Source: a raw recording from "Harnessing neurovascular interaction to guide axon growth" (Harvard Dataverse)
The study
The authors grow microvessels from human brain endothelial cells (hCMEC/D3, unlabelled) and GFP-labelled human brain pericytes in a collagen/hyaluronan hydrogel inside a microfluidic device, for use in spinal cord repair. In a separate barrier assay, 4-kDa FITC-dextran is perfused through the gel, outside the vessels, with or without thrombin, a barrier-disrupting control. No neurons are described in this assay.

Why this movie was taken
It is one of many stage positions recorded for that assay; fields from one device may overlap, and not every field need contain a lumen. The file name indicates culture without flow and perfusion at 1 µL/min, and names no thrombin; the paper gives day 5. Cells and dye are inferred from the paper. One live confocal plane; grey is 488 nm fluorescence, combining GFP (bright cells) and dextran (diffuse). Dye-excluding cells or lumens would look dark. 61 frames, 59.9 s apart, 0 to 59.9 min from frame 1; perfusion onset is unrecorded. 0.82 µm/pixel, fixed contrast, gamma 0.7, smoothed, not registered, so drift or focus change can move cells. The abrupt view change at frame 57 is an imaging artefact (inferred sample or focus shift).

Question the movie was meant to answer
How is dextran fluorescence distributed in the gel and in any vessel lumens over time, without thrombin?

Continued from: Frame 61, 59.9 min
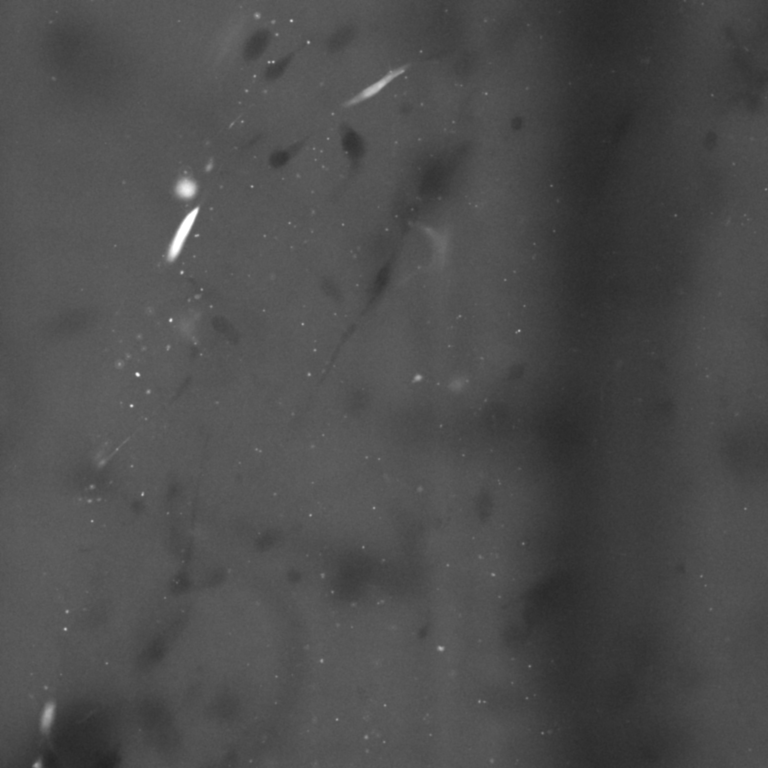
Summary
The system is a cell-seeded gel in which GFP-positive pericytes sit among dark, dye-excluding cells, probably unlabelled endothelium. Small dextran is supplied around them and should pass readily through water-filled pores. At 0 min the gel was nearly dark. Dye and particles then arrived together in a burst from about 2 to 5 min, on both sides of the dark band at once, which suggests a nearby source above, below or alongside. Filling slowed three- to six-fold after that. Beyond the band, haze had reached about four-fifths of its final level by 23 min. Beside the band the near side matched it by about 23 min and ended slightly brighter; around the tailed pericyte it drew level by 38.9 min. The gel below the club-shaped pericyte was still at about half that level at 54.9 min. Meanwhile particles lodged along the band and cell-sized bodies drifted past anchored cells, indicating slow flow. The branched and then the tailed pericyte faded as the club-shaped cell and compact body sharpened and rings around lodged particles closed to points. Together these show gradual movement of the plane in depth, rather than retraction or general GFP loss. At 55.9 min the view shifted to different cells, where dye was already widespread and stable through 59.9 min.

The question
The movie answers this partly. It clearly shows dextran entering the field without thrombin: it is scarce at 0 min, uneven at 7.0 min, nearly level in the upper near side and beyond the band by 38.9–46.9 min, and still much lower below the club-shaped pericyte at 54.9 min. Most of it is probably in gel, but the travelling bodies imply open fluid nearby. The slow focus change cannot be separated from filling in fine detail. The frames from 55.9 min add a fairly even but different view and cannot extend that time course. Distribution in vessel lumens is not answered, because no walled lumen is identified. The dark band and the large dark area stay darker than the gel, but neither can be read as a tight vessel. Intensity is uncalibrated and includes GFP, so permeability cannot be derived here.

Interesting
1. Cell-sized bright bodies move toward the particle field at about 4–15 µm/min for many minutes, and single bodies also switch to 30–60 µm/min, often as they near the field (3–52 min). They could be detached pericytes or aggregates rolling on the gel and lifting into faster fluid. Flow is likely; their identity and the reason for the speed changes are unknown. Red-labelled pericytes, inert beads and a pump-stop test would separate these.

2. Dextran fills neighbouring gel regions at different rates after a shared burst (2–54.9 min). Path length, a boundary at the band, or local matrix density could cause this. The difference is clear, its cause uncertain. Photobleaching recovery in each region, with z-stacks and a structural gel label, would distinguish local diffusion from supply.

3. Dark spindles lie end to end in the last view (55.9–59.9 min), with a long thin tail. They could be an endothelial cord that has not hollowed. I am moderately sure they are cells, and unsure of their type or whether they connect. CD31 and VE-cadherin staining with z-stacks would identify endothelium, junctions and any lumen; following them over days would show whether cords open.

